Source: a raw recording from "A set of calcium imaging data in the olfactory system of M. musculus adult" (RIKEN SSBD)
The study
In vivo two-photon GCaMP imaging of the adult mouse olfactory system, from sensory neurons and their axon terminals to mitral/tufted cells. The collection compares activity during nasal airflow (natural breathing, artificial sniffing or continuous flow) and during odors at several dilutions.

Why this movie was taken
It is one odor trial of many, octylamine 1:100 (dilution inferred from the file name), in a living tracheotomized mouse with artificial sniffing, one cycle per 0.6 s (inferred). GCaMP3 reports calcium in what are inferred to be mitral/tufted cell dendrites in glomeruli. Both panels show the same 509 x 509 µm field (1.99 µm per pixel). Left: fluorescence in gray, lightly smoothed. Right: dF/F against the mean of 48-53 s, blurred: black no change, red +30%, yellow +80%, white +150% or more, blue -25%, cyan -50%. 88 frames, 0.429 s apart, 3-frame running mean, cover 39.9-77.3 s of an 81 s recording. Odor onset is not recorded; about 55 s (near frame 36) is inferred from sampled trials of this series; offset is unknown. No motion or bleaching correction; single sniffs are not resolved, and flicker or banding may be aliasing.

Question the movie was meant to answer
Does calcium signal change across the field around the inferred odor time and, if so, where, in which direction and for how long?

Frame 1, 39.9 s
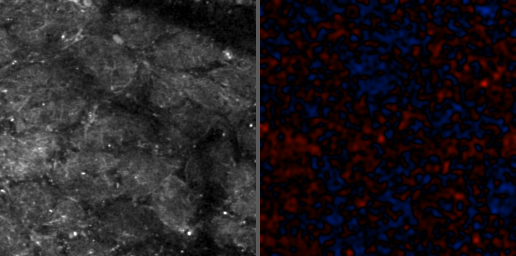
The mitral and tufted cells here are probably at pre-odor baseline, with their apical dendrites packed into glomeruli. GCaMP3 outlines these as rounded, finely textured domains, many about 80-130 µm across, separated by darker seams that probably hold periglomerular cells, other processes and small vessels. The broad dark strip along one edge is probably a larger surface vessel.

In the mouse bulb generally, each glomerulus gathers axons from sensory neurons expressing one odorant receptor. Their glutamate depolarizes the tuft dendrites, and calcium enters through voltage-gated channels and NMDA receptors. Periglomerular and short-axon cells restrain this drive within and between glomeruli, so an odor can raise calcium in some and lower it in others. Airflow alone can also drive the sensory neurons, which are mechanosensitive, so artificial sniffing probably sustains some of the resting activity. Octylamine, a volatile amine, will test which glomeruli depart from that state, and for how long.

No glomerulus stands out yet: relative to the later reference period, the dF/F is a weak mosaic of small rises and falls that ignores glomerular borders, mostly noise. A faint band of slight increase crosses several glomeruli, which suggests sniff aliasing or slight movement rather than selective activation. Uneven resting brightness may reflect expression and depth as much as calcium.

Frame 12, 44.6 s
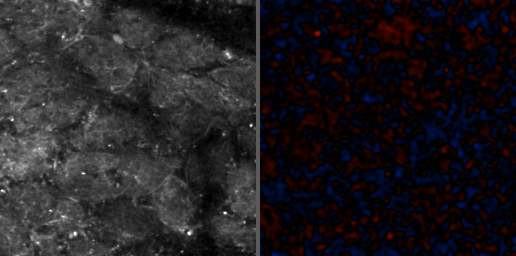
The mitral and tufted cells remain at baseline, and no glomerulus has switched into a sustained response. Their tufts show only small, passing departures from the reference level. One glomerulus at a side edge of the field, well away from the vessel, stays about 5% low until about 42.5 s, then returns to the reference level. The brightest glomerular region stays slightly high until about 41.6 s, then also settles. By 44.6 s a rise of about 6% appears in a glomerulus beside the large vessel, too new and too small to call a response.

Because some of these patches are roughly glomerulus-sized and last about two seconds, they are probably not all noise. Cells sharing a glomerulus receive common sensory input and are electrically coupled in other work, so their dendrites could drift together as airflow drive and local inhibition vary. Slight focus shifts or sniff aliasing could look similar. The band seen at the start has faded, so it was not sustained activation. An odor response should exceed this wandering.

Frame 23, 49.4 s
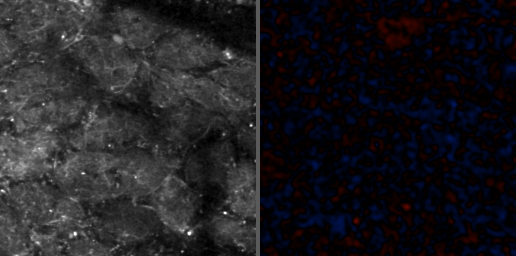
Before the inferred odor time, individual glomeruli are already producing brief, local calcium rises, so resting activity here is intermittent. The glomerulus beside the large vessel pulses twice, peaking near 9% at 45.1 s and near 6% around 47 s with a lull at 45.9 s, reaches the reference level by 47.6 s and rises faintly again by 49.4 s. A second patch, in small glomeruli near the field edge opposite the vessel, appears by 45.5 s, peaks at about 6% around 46.8-47.2 s, is gone by about 48 s and sits slightly low by 49.4 s.

Their different onsets and roughly glomerulus-scale extent argue against a field-wide airflow effect or focus shift. In slice work, tuft dendrites of one glomerulus can depolarize together for about a second or more, helped by electrical coupling and glutamate spillover, then be curbed by local inhibition; that probably fits here. Sniff-locked activity could also contribute, because at this frame rate a 0.6 s sniff cycle would alias to about 1.5 s.

Neither rise is sustained, and both stay under 10%. The calmer map from 48.5 s partly reflects overlap with the reference window, not necessarily quieter cells.

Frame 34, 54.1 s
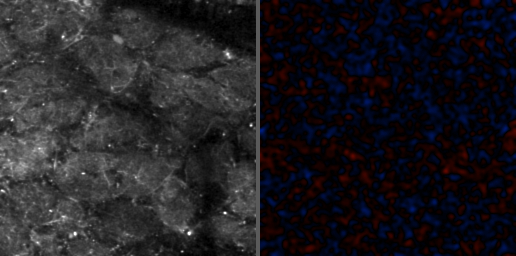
The mitral and tufted cells are still in their resting state at 54.1 s, just before the inferred odor time, with no glomerulus showing a sustained response. The tuft beside the large vessel completes another small cycle: its calcium is still slightly raised at 49.4 s, fades through 50.2 s, reaches the reference level by 51.1 s, sits slightly low at 51.9-52.4 s and is nearly back by 53.2 s. This dip need not be inhibition. The tuft's own earlier rise lifts the 48-53 s mean, so a return to true rest would read as slightly negative.

Part of an elongated central glomerulus rises weakly at 52.4-53.2 s and fades by 54.1 s. A dim neighbouring glomerulus shows a faint, patchy rise at 53.2-54.1 s, though its low resting fluorescence exaggerates noise. These scattered, unsynchronized changes fit continued spontaneous or airflow-driven activity, probably limited by local inhibition, and give no clear sign of odor-driven receptor input yet.

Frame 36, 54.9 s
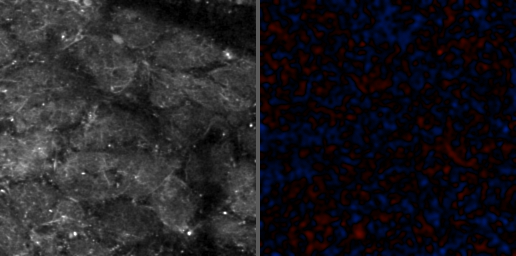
The mitral and tufted cells are still at rest at 54.9 s: no tuft shows a calcium rise beyond the earlier spontaneous wandering, so octylamine-driven receptor input is not yet evident. If the odor arrives near 55 s, receptor transduction, synaptic drive and GCaMP3's slow rise would each delay a visible response.

The most coherent change is in one glomerulus, where part of the tuft, near its curved, bright processes, is weakly raised at 54.1 s, most compact at 54.5 s and breaking up by 54.9 s. This is probably another brief shared depolarization in a subset of dendrites. The dim glomerulus I noted before keeps a faint rise, now a curved streak along its border; an active process or a slight focus shift could produce it.

The brightest glomerular region slips from slightly above to slightly below reference, and a glomerulus beside the large vessel also reads slightly low. These dips are too shallow to call odor-evoked inhibition. A small new rise far from the vessel needs to persist before it counts.

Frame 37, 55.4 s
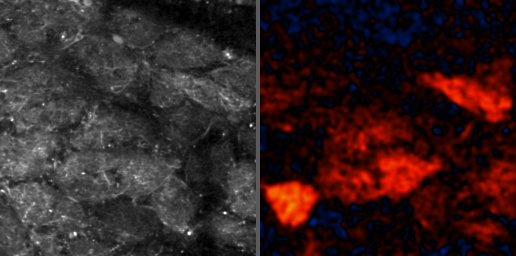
Mitral and tufted tufts in several separate glomeruli switch on together within one frame, the first clear break from rest and probably the octylamine response. The same tufts start within about half a second of this time in two other octylamine trials, so the trigger is timed, although an accompanying airflow change is not excluded. Odor-bound receptors are probably now driving glutamate release from the sensory axons, opening the calcium routes described earlier. The strongest tuft, far from the large vessel, reaches roughly 40-50%. An elongated glomerulus nearer the vessel reaches roughly 30-40%, and others rise more weakly. The frame averaging probably blunts this onset.

The strongest tuft fills almost to its border while adjacent tissue stays near or slightly below reference. That fits apical dendrites confined to one glomerulus, and it argues against movement or a field-wide airflow effect. Graded strengths probably reflect how well each receptor type binds octylamine, shaped by local inhibition. The shallow dips are not yet convincing suppression.

The elongated central glomerulus rises strongly at one end and weakly at the other, so it is probably two glomeruli.

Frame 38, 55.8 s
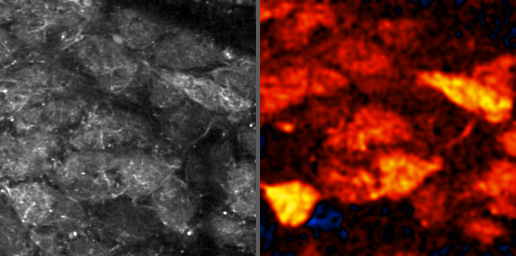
Octylamine's drive is now both deepening and spreading across the bulb. The tuft far from the vessel and the elongated one near it have roughly doubled, to about 80% or more. Several glomeruli that were near rest at 55.4 s now reach roughly 20-40%. These recruits probably get weaker or later receptor input, or their calcium needs longer to become detectable; frame averaging prevents a firm ranking.

The response still respects glomerular borders: a narrow quiet seam separates two newly active neighbours. The brightest resting region stays near reference, so resting fluorescence does not predict tuning.

A thin curved process between glomeruli also rises, probably a mitral or tufted cell dendrite carrying activity outside the tuft. A compact spot reaches about 60%, perhaps a cell body or a dense dendritic cluster.

Beside the strongest tuft, a small glomerulus dips to roughly 10% below reference. Lateral inhibition from periglomerular or short-axon cells could do this, but so could a drop in its own sensory input: in other work, suppressed mitral/tufted calcium was nearly always matched by reduced glutamate onto the same tuft [PMC8059884].

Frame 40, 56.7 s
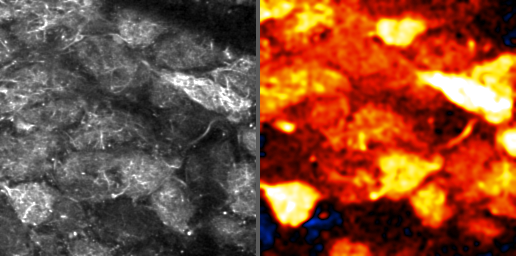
Octylamine recruitment is now staggered, and response timing is separating from strength. One glomerulus beside the large vessel, barely raised at 55.8 s, reaches roughly 55% at 56.2 s and over 100% by 56.7 s, passing the central glomeruli that started earlier and are now at about 75-85%. A small glomerulus cut by the field edge, next to the end of the elongated tuft, climbs faster still, from about 40% to the display limit of 150% in those two frames. So weakness at 55.8 s did not always mean weak input. Later recruits may have slower receptor drive, or need another sniff or release from inhibition to fire strongly; single sniffs are not resolved here.

The elongated tuft overtakes the early leader and also reaches the display limit, so its true peak is hidden. Other glomeruli switch on too, including one at the field edge opposite the vessel. The curved process brightens further, supporting a dendrite active along its length.

Diffuse rises between glomeruli may be out-of-focus tufts. Yet the dim glomerulus beneath the elongated one stays within about 10% of reference, and the low patch beside the early leader persists, though broken up. That leaves local suppression or weaker local input possible, not proven.

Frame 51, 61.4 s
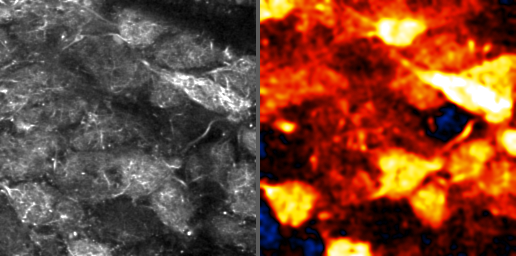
Octylamine's broad early response is narrowing as glomeruli take different courses. The elongated tuft stays at or near the display limit and the glomerulus beside the vessel peaks near 150% and is still above 110%, probably because their receptor input continues. The early leader slides to roughly 80-100%, consistent with receptor adaptation, presynaptic inhibition or synaptic depression. A round glomerulus near the vessel loses most of its 30-40% rise by 57.5 s, nears the resting level by 58.4 s, then recovers slightly. Inhibition overtaking excitation could truncate it, as could brief sensory input; in other work some glomeruli receive glutamate only just after odor onset [PMC8059884].

The small glomerulus beside the early leader reverses its dip, jumps to about 60% by 57.9 s and falls back to about 20% by 61.4 s. A thin process some distance away brightens and fades almost in step, so the two may share a cell or a drive.

Recruitment also continues: the glomerulus at the edge opposite the vessel nears the limit by about 58 s, while one beside the curved process climbs slowly to about 60%.

The dim glomerulus beneath the elongated tuft falls only about 5-10% but stays low from 57.5 s, now the best case for suppression.

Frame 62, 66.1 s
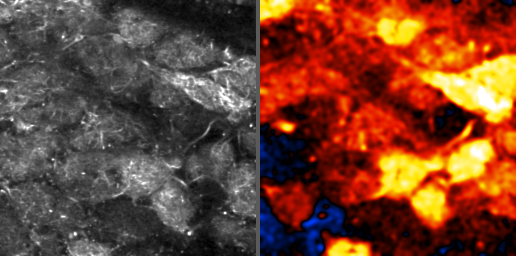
Octylamine's response is now ending in some glomeruli while it still builds or holds in others. The early leader falls from roughly 80-90% to about 30% by 64.0 s, then more slowly to about 20%, and the strong small glomerulus at the field edge beside the elongated tuft falls from about 140% to about 60%. Meanwhile the glomerulus beside the curved process climbs past 100%. The rounder central tuft rises from about 75% to 100% while its partner barely changes, and the elongated tuft and the one beside the vessel ease only partly. This divergence argues against odor offset or bleaching alone. It could come from local circuits or from the sensory input itself, which in other work adapts in some glomeruli and facilitates in others during one odor [PMC8059884].

The small glomerulus next to the early leader drops below rest from about 63 s and reaches roughly -10%, while a compact spot inside it remains raised. A larger domain along the same side also sinks, more shallowly. Delayed inhibition through periglomerular or short-axon cells could explain both, as could loss of resting drive. The dim glomerulus beneath the elongated tuft recovers nearly to rest by 66.1 s, so its suppression, if real, was temporary.

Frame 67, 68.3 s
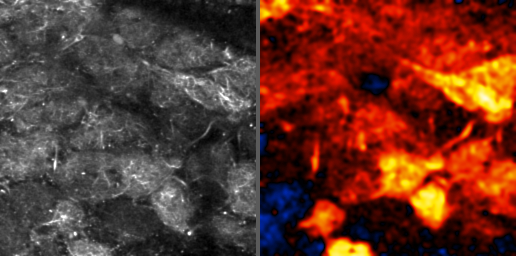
The bulb switches abruptly to a new pattern, probably because octylamine has ended; two other octylamine trials switch within about half a second of the same time. The tuft beside the vessel and the one beside the curved process fade gently until about 67.4 s, then drop steeply to roughly 20% and 40% by 68.3 s. The small edge glomerulus by the elongated tuft is nearly at rest, and the sunken larger domain returns to rest. Such synchrony suggests lost receptor drive, with GCaMP3's decay smoothing the fall. The elongated tuft eases more slowly, one central tuft starts down to about 60% and its rounder neighbour holds near 90%, perhaps through slow odor clearance or self-sustained dendritic depolarization.

The small glomerulus next to the early leader reverses, from about -10 to -15% at 67.0 s to about +50% at 68.3 s, with its processes visibly brightening while nearby bright spots stay put, so focus shift is unlikely. Release from inhibition or rebound firing could drive this off-response. Prior suppression is not required, though: in one of the other trials the same glomerulus rises at this time from above rest. The early leader meanwhile drops below rest, perhaps inhibited in turn or losing resting input. The thin process that brightened with the small glomerulus early in the response lights up with it again.

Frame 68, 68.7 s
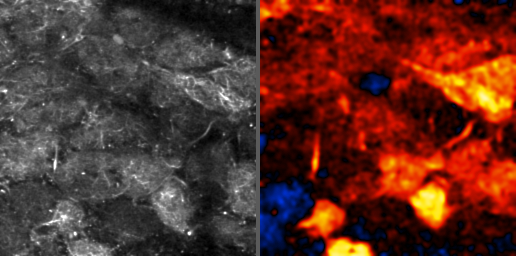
The bulb keeps settling after the presumed end of octylamine, and the central glomeruli now part ways. One central tuft, at about 60% at 68.3 s, falls to roughly 40% by 68.7 s, while its rounder neighbour stays near 90%. The glomerulus beside the vessel is now close to rest. Broad, weaker rises across other glomeruli also fade, consistent with falling receptor drive and GCaMP3 decay. The elongated tuft eases to just under 80% and the one at the edge opposite the vessel stays high, perhaps through lingering odor or sustained dendritic depolarization.

The off-response persists: the small glomerulus stays around 50-60%, and the thin process brightens further. Beside them, the early leader's dip widens and deepens to about -10 to -15%, which favours active inhibition or lost resting drive over simple recovery. A compact low patch between glomeruli nearer the vessel also persists and deepens to about -10%; its cellular source is unclear.

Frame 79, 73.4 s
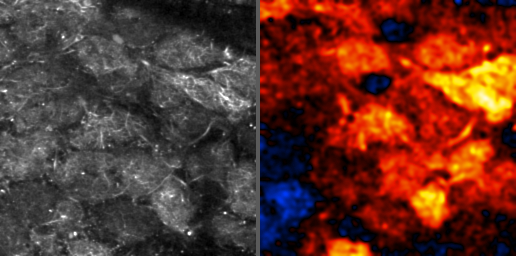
The off-response ends while a slower second rise builds elsewhere, so the bulb is reorganizing rather than decaying to rest. The small glomerulus next to the early leader falls from about 60% to about 10% by 73.4 s, and its thin process fades with it, strengthening the link between them. Inhibition or exhausted rebound could end their roughly five-second burst.

Meanwhile, a central glomerulus with branching dendrites climbs steadily from about 20% to 40-55%. The tuft beside the curved process and a second vessel-side glomerulus regain calcium, the round glomerulus near the vessel rises to about 40%, the elongated tuft strengthens from about 75% to 95%, and the formerly suppressed dim glomerulus beneath it rises to about 25%. Lingering octylamine, returning airflow drive or release from inhibition could explain this, so the drop near 68 s was not simply a permanent loss of receptor drive.

The first vessel-side glomerulus, among the strongest responders, instead slips slightly below rest from about 71.7 s. The central tuft pair and the edge glomerulus decline, and the early leader stays low. These opposing courses could arise in local circuits or in each glomerulus's own sensory input. Similar opposite courses recur in another octylamine trial, so focal drift is an unlikely main cause.

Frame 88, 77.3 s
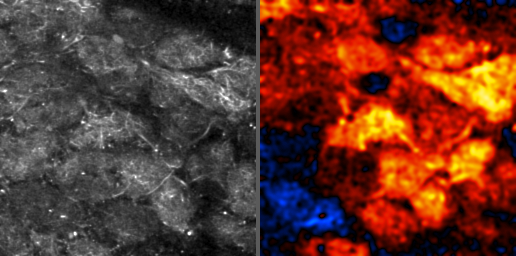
The bulb has still not returned to rest about 9 s after the presumed odor end, and its glomeruli keep diverging. The central glomerulus with branching dendrites climbs from about 45-55% to 65-80%, fastest after 76 s, and one of the central pair recovers modestly to about 45%. The round central tuft sinks to about 60%, the edge glomerulus falls to about 25%, and the elongated tuft eases to about 80%. The vessel-side glomerulus that once exceeded 100% sinks to nearly 10% below rest. Residual octylamine decaying everywhere would not produce such opposite courses, so changing local inhibition, sensory input or airflow drive probably contributes.

The small off-responding glomerulus keeps falling past rest: it drops below by 74.3 s and reaches about -20% by 76-77 s, while a compact spot inside it stays near rest. This overshoot favours renewed inhibition or lost resting drive over a simply exhausted burst. Stable nearby spots argue against a large focus shift, but slow drift remains possible. Recovery lies beyond this movie.

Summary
Each glomerulus gathers sensory axons that, in mouse generally, express one odorant receptor. Their glutamate depolarizes mitral/tufted tufts, local interneurons restrain them, and GCaMP3 reports the resulting calcium. From 39.9 to 54.9 s the tufts showed only weak, local, brief rises, under 10%. At 55.4 s several switched on together, probably driven by octylamine. By 56.7 s about half the field was raised by more than 30%, some glomeruli exceeded 100% and the elongated tuft reached the 150% display limit, while small areas fell.

Glomeruli then diverged: the early leader declined, others built slowly, and some sank slightly below rest. Near 68 s several dropped together, perhaps at odor offset, while the small glomerulus beside the early leader fired a burst of about five seconds, its second after one at 57-60 s. By 77.3 s it was about 20% below rest, the branching central glomerulus had climbed to 65-80%, and a vessel-side glomerulus that had peaked near 150% was almost 10% below rest. Two other octylamine trials of the same field show nearly the same onset, the same switch near 68 s and much of the same divergence.

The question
Partly answered. Calcium clearly changes at the inferred odor time: 54.1 s shows rest, 55.4 s the first coordinated rises and 56.7 s strong activation in separate glomeruli across the field, bounded by their borders. Direction is mostly up, with smaller decreases, mostly 5-20%, that appear, reverse or return (56.7, 68.3, 77.3 s). Duration varies from about a second or two to more than 20 s, and activity outlasts the movie. The repeat trials show that the changes follow a fixed schedule, probably odor on near 55 s and off near 67-68 s. The movie still cannot fix odor latency or prove that octylamine rather than airflow caused the change, because onset and offset are unrecorded and there is no blank trial. The field shows no measurable sideways drift, but slow depth changes were not corrected, so small decreases remain less certain.

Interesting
1. The small glomerulus beside the early leader dips, bursts, dips, bursts again near 68 s and dips once more. This could reflect lateral inhibition and rebound, but one repeat trial shows the late burst without a preceding dip, and in other work suppressed mitral/tufted calcium usually follows reduced glutamate input [PMC8059884]. Fairly sure of the pattern, unsure of the cause. Log odor timing, image glutamate and calcium in the same tuft, and silence periglomerular and short-axon cells.

2. The branching central glomerulus climbs to 65-80% long after the presumed offset, while the early leader and a strongly responding vessel-side glomerulus sit below rest. Slow disinhibition, changed sensory input or airflow could explain it. Focal drift is less likely, because late rises in the first and falls below rest in the other two recur in both repeat trials. Fairly sure that they diverge, unsure why. Use longer recordings, blank trials, and imaging of receptor axon terminals.

3. Thin processes between glomeruli brighten during the response: a curved one from 55.8 s, and another that follows both bursts of the small glomerulus, in this and the repeat trials. They may be dendrites carrying glomerular activity. Moderately sure they are neuronal, unsure of type. Sparse labelling and z-stacks could trace them to their cells.

